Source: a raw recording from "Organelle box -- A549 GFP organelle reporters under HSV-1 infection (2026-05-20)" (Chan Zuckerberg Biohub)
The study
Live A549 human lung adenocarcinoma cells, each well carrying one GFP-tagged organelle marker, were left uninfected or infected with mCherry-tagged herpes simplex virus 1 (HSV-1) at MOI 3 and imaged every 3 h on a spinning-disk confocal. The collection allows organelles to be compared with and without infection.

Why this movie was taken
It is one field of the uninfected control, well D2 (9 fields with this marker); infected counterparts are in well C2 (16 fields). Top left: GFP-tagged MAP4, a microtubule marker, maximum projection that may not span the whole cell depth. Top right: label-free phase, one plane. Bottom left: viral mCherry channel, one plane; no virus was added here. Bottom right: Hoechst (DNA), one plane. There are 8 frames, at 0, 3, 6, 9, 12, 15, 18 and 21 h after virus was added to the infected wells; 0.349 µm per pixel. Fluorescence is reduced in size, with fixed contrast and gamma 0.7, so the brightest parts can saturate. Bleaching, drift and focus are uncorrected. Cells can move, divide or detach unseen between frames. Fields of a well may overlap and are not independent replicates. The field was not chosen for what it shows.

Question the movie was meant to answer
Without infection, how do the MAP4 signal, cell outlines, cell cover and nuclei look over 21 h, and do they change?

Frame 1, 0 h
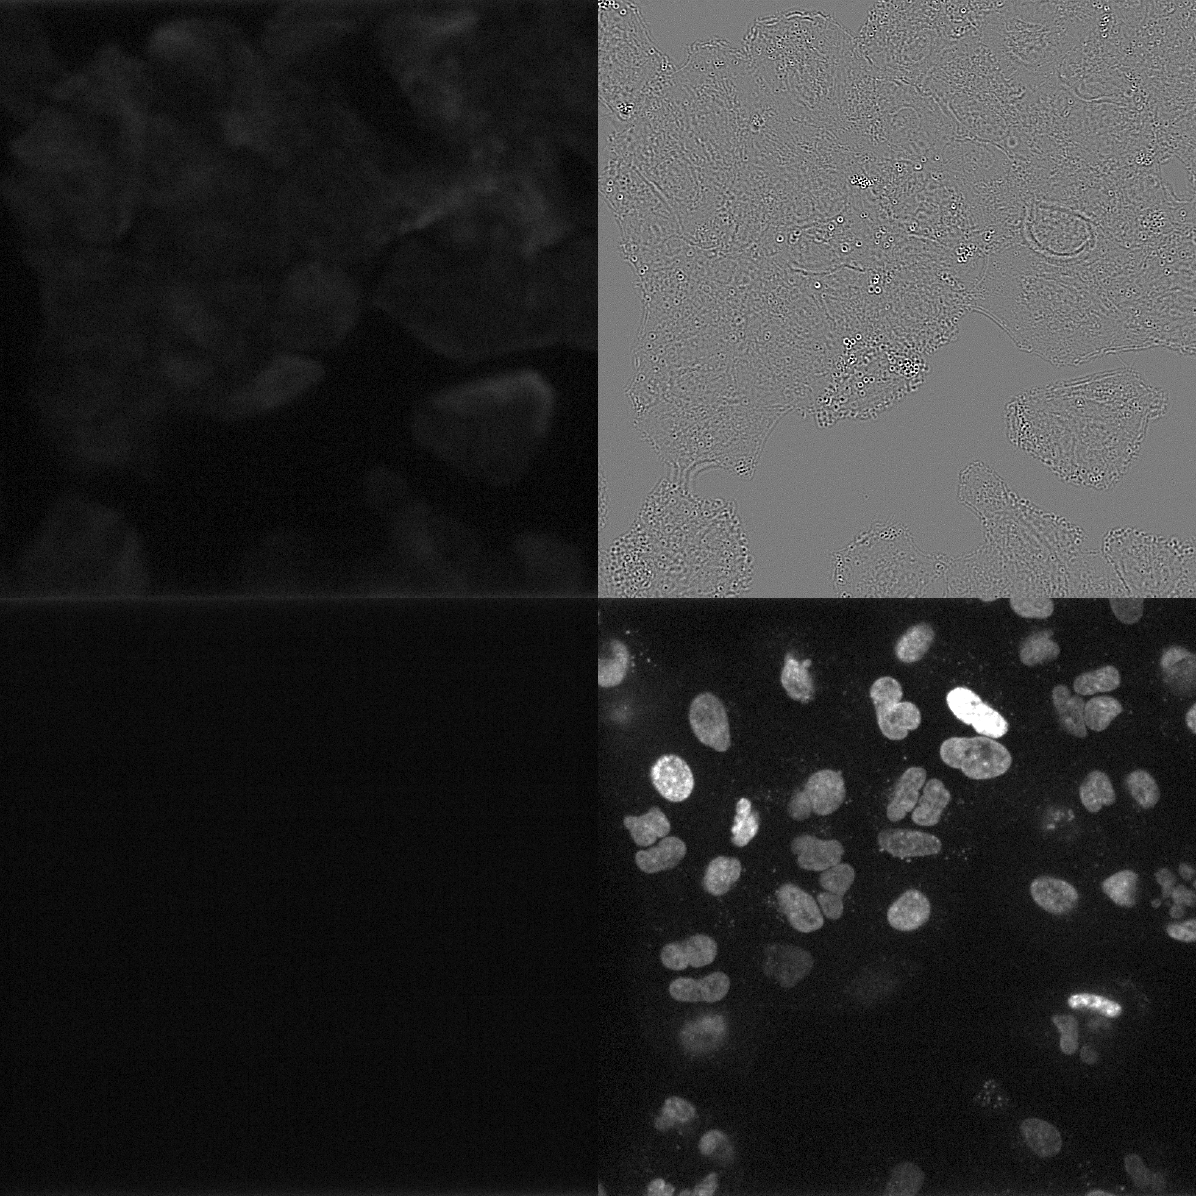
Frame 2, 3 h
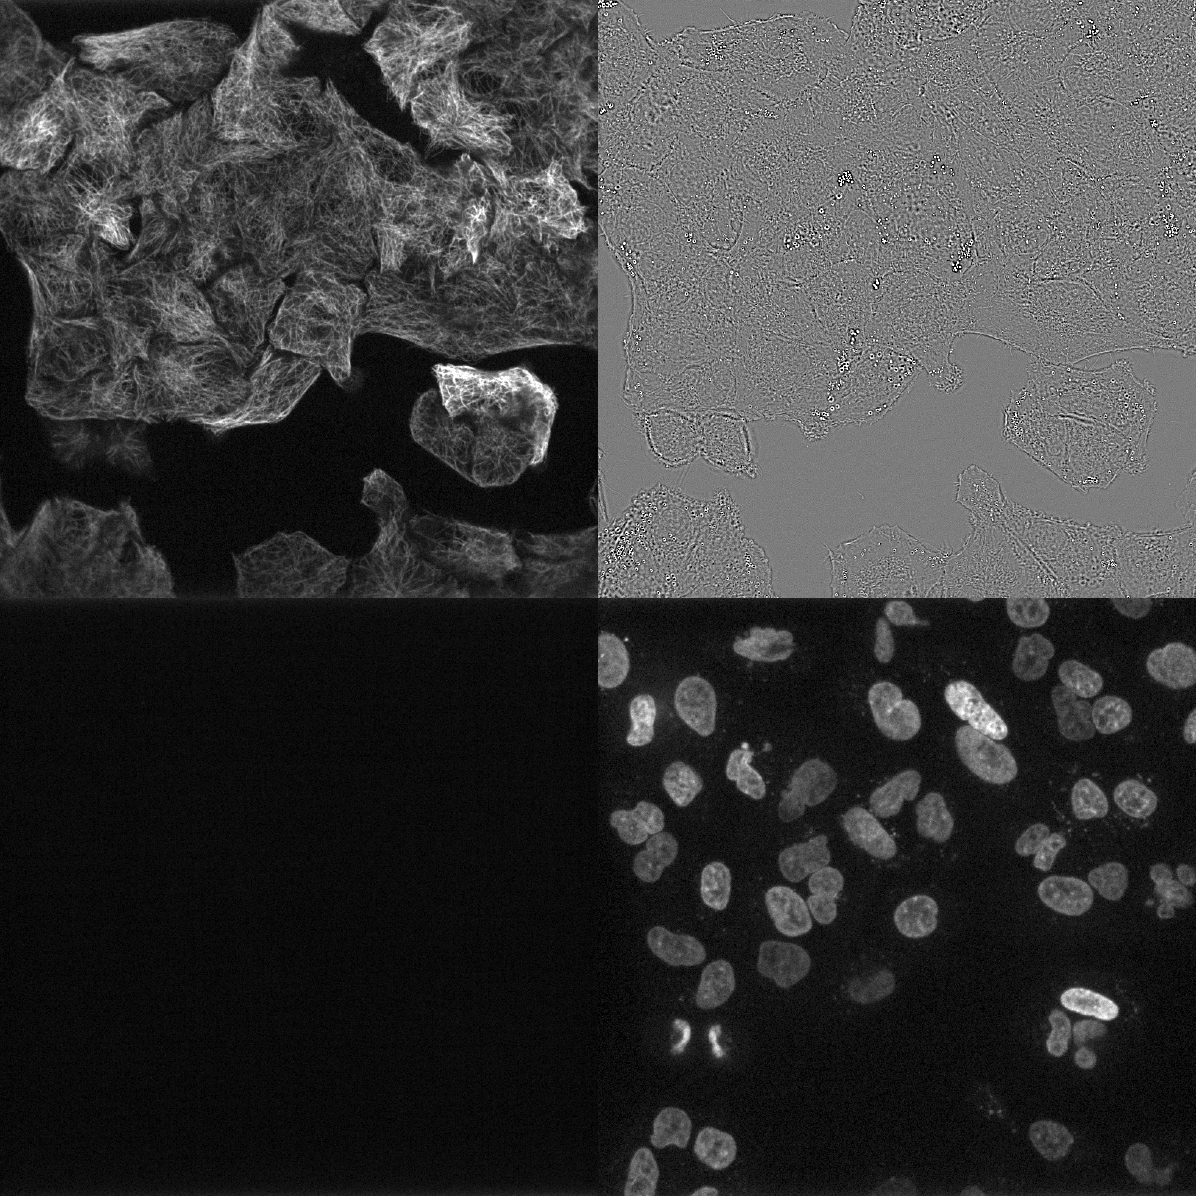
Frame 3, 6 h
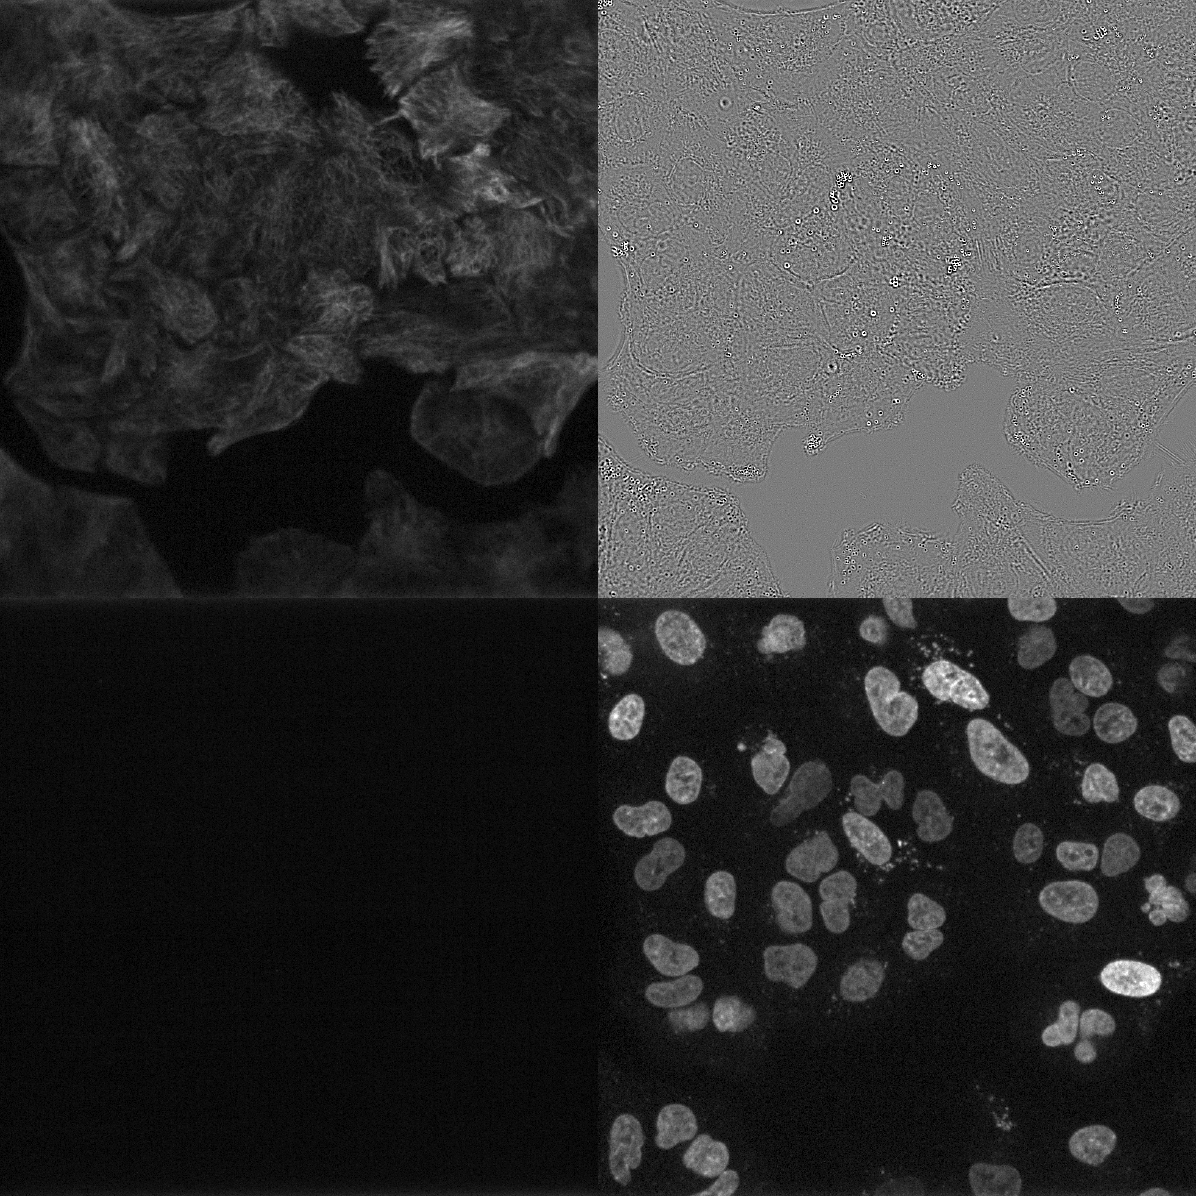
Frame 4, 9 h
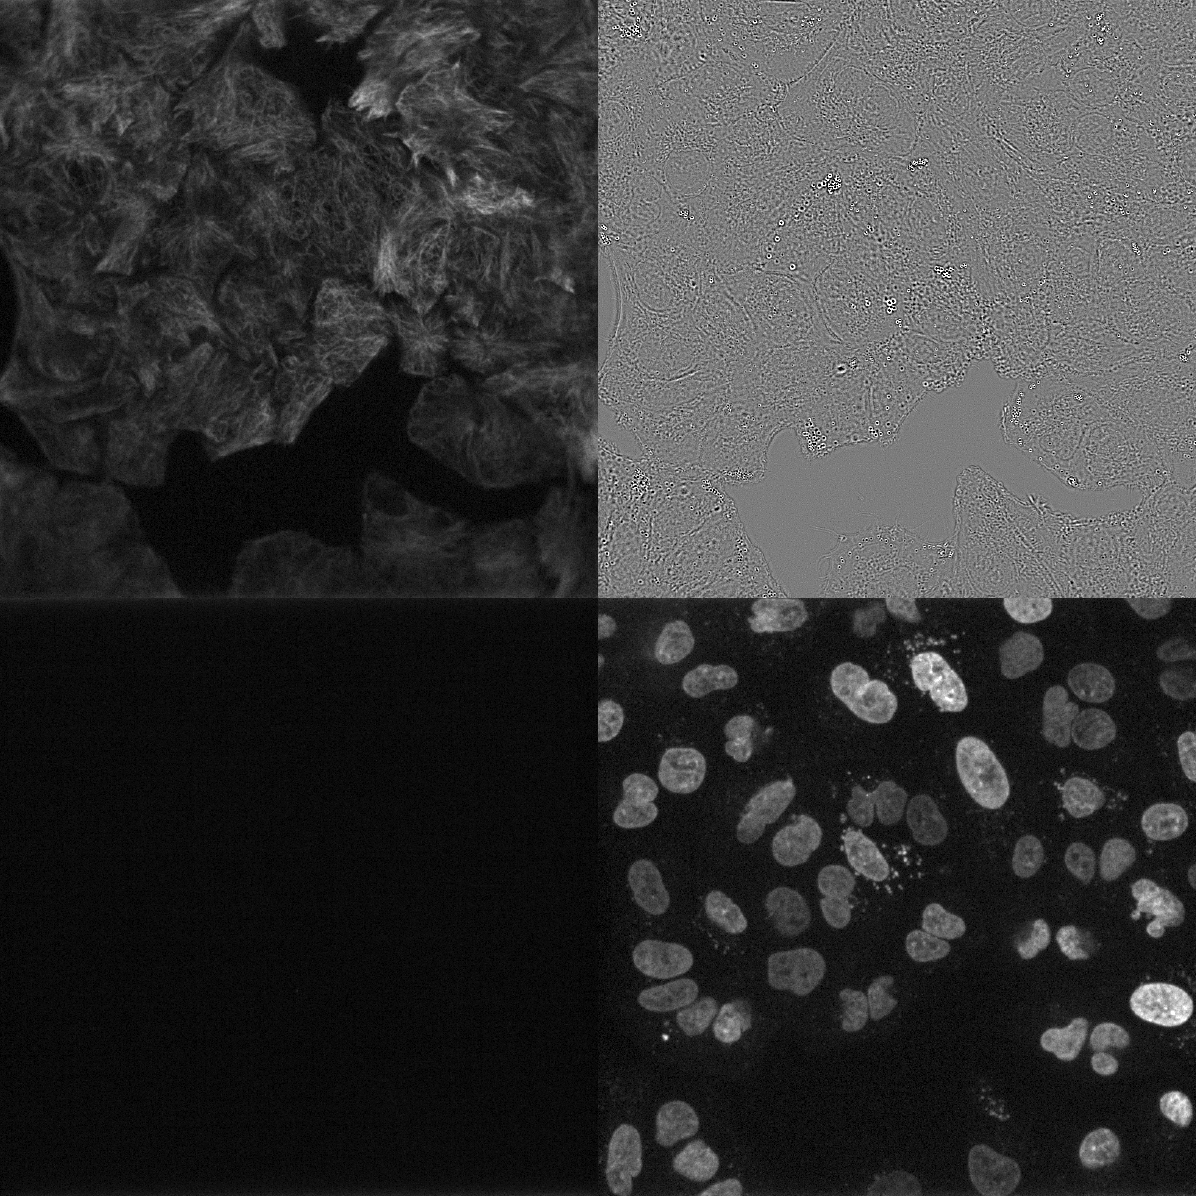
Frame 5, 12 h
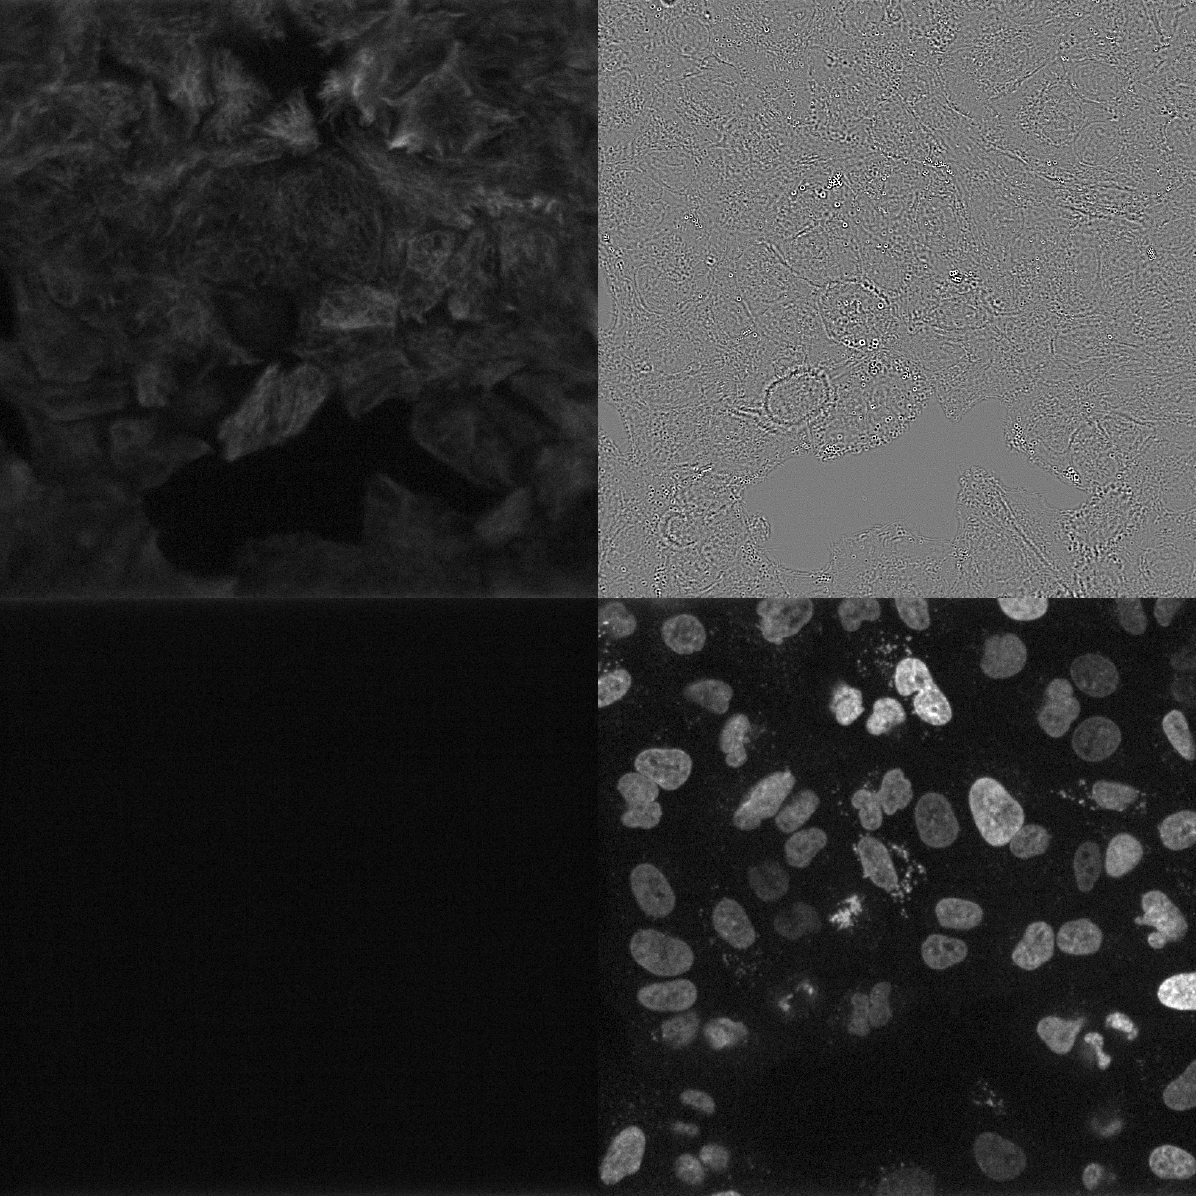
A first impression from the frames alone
The unusually large nucleus that enlarges for hours is the one that later divides unevenly, leaving a dumbbell nucleus. Seen: one oval nucleus can be followed by position from 0 to 12 h as it becomes one of the largest in the field. At 15 h its place holds two uneven, very bright chromatin masses plus a fragment. At 18 and 21 h a bright nucleus and a narrow-necked dumbbell lie there. Two nearby cells at 15 h, one in prometaphase and one pinched, had smaller nuclei beforehand and appear to leave cleaner pairs. Established: tetraploid cells and cells with extra centrosomes are prone to multipolar or lagging anaphase. Inference: the segregation error may have been predictable from nuclear size, which the notes do not link. This is one cell with 3 h gaps.

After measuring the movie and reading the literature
A large nucleus divides unevenly; most do not
In an uninfected lung cancer culture the largest nucleus in view divided unevenly and apparently left a bright nucleus and a dumbbell-shaped one, but of 12 large nuclei followed through division in three fields only two did this, so size did not measurably predict the error.

The test the claim needs, whether large nuclei err more often, was run in three fields of one well and does not support it. DNA content, centrosomes and minute-scale lineage cannot be tested here.

The event itself is real. One oval nucleus is followed from 0 to 12 h and is the largest segmented from 3 to 12 h (290 to 355 µm²). Its growth is about 18% between 3 and 6 h, then flat. At 15 h its place holds two condensed masses and a fragment, in a cell whose MAP4 looks mitotic. One mass has about 1.8 to 1.9 times the in-plane Hoechst of the other at three thresholds. At 18 and 21 h a bright nucleus and a narrow-necked dumbbell lie nearby, at 1.5 and 1.8 to 1. That the dumbbell is a daughter is inferred from least displacement, with an unseen 32 µm move.

Does size foretell this? Of 12 large nuclei (at least 275 µm²) with readable daughters, 2 gave daughters at 1.5 or more; the other 10 lay between 1.01 and 1.17. Of six smaller mothers one reached 1.65 in one frame, and another left a pinched mass and a blebbed daughter. Area does not track unevenness (17 divisions, rho 0.10, p=0.70). These numbers are small and daughters were paired by eye.

One result speaks for the claim. The second uneven division, in D2_6, came from the largest nucleus of all (395 µm²) and stayed at 1.5 to 1.6 for three frames, with a Hoechst-positive tail between daughters. The index ranks third. The second-largest, 366 µm², ended at 1.03. A modest effect in the very largest nuclei is therefore open.

Could the data form have made it? Partly. Hoechst is one slice, and two other anaphases read 1.64 and 1.53 before settling at 1.03 and 1.01, while even pairs later drift to 1.3 to 1.5. Persistence over three frames, the fragment and the dumbbell shape argue against a pure artefact, but equal DNA is not excluded. Three-hour sampling hides the anaphase itself.

The best reading is a sporadic uneven anaphase in an aneuploid cancer line; the mechanism is untested. The nearest paper opened, PMC13267767, documents unequal segregation in 158 doubled lineages; others describe multipolar and lagging segregation. What is left as new is one untreated A549 example. Volume and DNA from z-stacks before every mitosis would settle the rest.

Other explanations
1) Near-tetraploid mother with extra centrosomes, spindle multipolar or coalesced. For: size, high Hoechst, three pieces at 15 h, second uneven case in the largest nucleus. Against: 10 of 12 large nuclei split near-evenly; ploidy and centrosomes untested; late G2 also enlarges nuclei. About 25% as mechanism in this cell.
2) Apparent unevenness from one tilted confocal plane plus saturation. For: two anaphases at 1.64 and 1.53 became 1.03 and 1.01; even pairs later drift (D2_3 535:379; others 1.34 and 1.48). Against: index imbalance lasts three frames; fragment visible. About 25% for the imbalance; does not explain the dumbbell.
3) Wrong lineage: dumbbell from another of the three 15 h mitoses. For: 3 h gap, 32 µm move, dimmer than the supposed sister. Against: displacement assignment, and the other two mitoses have matched pairs. About 20%.
4) Imaging or Hoechst stress as contributor. Not testable; most mitoses in the same wells look even. About 10%.
These overlap and do not sum to one.

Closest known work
Nearest: PMC13267767 (opened, passages): 158 whole-genome-doubled HCT116 lineages filmed every 2 h; 67% of non-proliferative lineages had multipolar segregation at first mitosis, with unequal daughters. Same: sparse time-lapse of missegregation. Differs: induced doubling, other line, far more cells. Left as new: only a single untreated A549 example; nuclear size as predictor was not seen in the passages read, and is not established here.
PMC3208627 (opened, passages): tetraploid cells divide bipolarly or multipolarly; 36% (HCT116) to 93% (HeLa) multipolar spindles. Differs: ploidy known, centrosomes stained.
PMC2719800 (opened, passages): multipolar prometaphases bipolarise and leave lagging chromosomes; fits two masses plus a fragment.
PMC13325660 (opened, passages): spontaneous tripolar mitosis at about 1 to 2% in MCF10A.
PMC9957731 (not opened, abstract): asymmetric mitosis in forming giant cancer cells.

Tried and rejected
My first version used three large nuclei picked by eye; replaced by a size-defined list, which added one case for the claim and eight against. Daughters were still paired by eye. One large D2_6 nucleus was unreadable (daughter out of frame) and one large D2_3 nucleus at 0 h was lost to blur. The small-mother group is not a census: three pairs were dropped for merged, missing or doubtful mother tracking. The two D2_3 mothers that divided side by side between 18 and 21 h were paired by position. First watershed split of the D2_6 touching pair failed; straight cuts gave 1.11, 1.09, 1.48. Also noted: a two-nucleus D2_3 site gives a Y-shaped metaphase at 21 h, outcome unseen. One D2_6 large cell left a pinched daughter, but at ratio 1.04 and its mother was already notched. Low-solidity counts as a dumbbell rate: rejected. Drift from 12 to 15 h: at most 1 px; the sizeable jump is 6 to 9 h, about 8 px. Infected wells and D2_0 not opened.

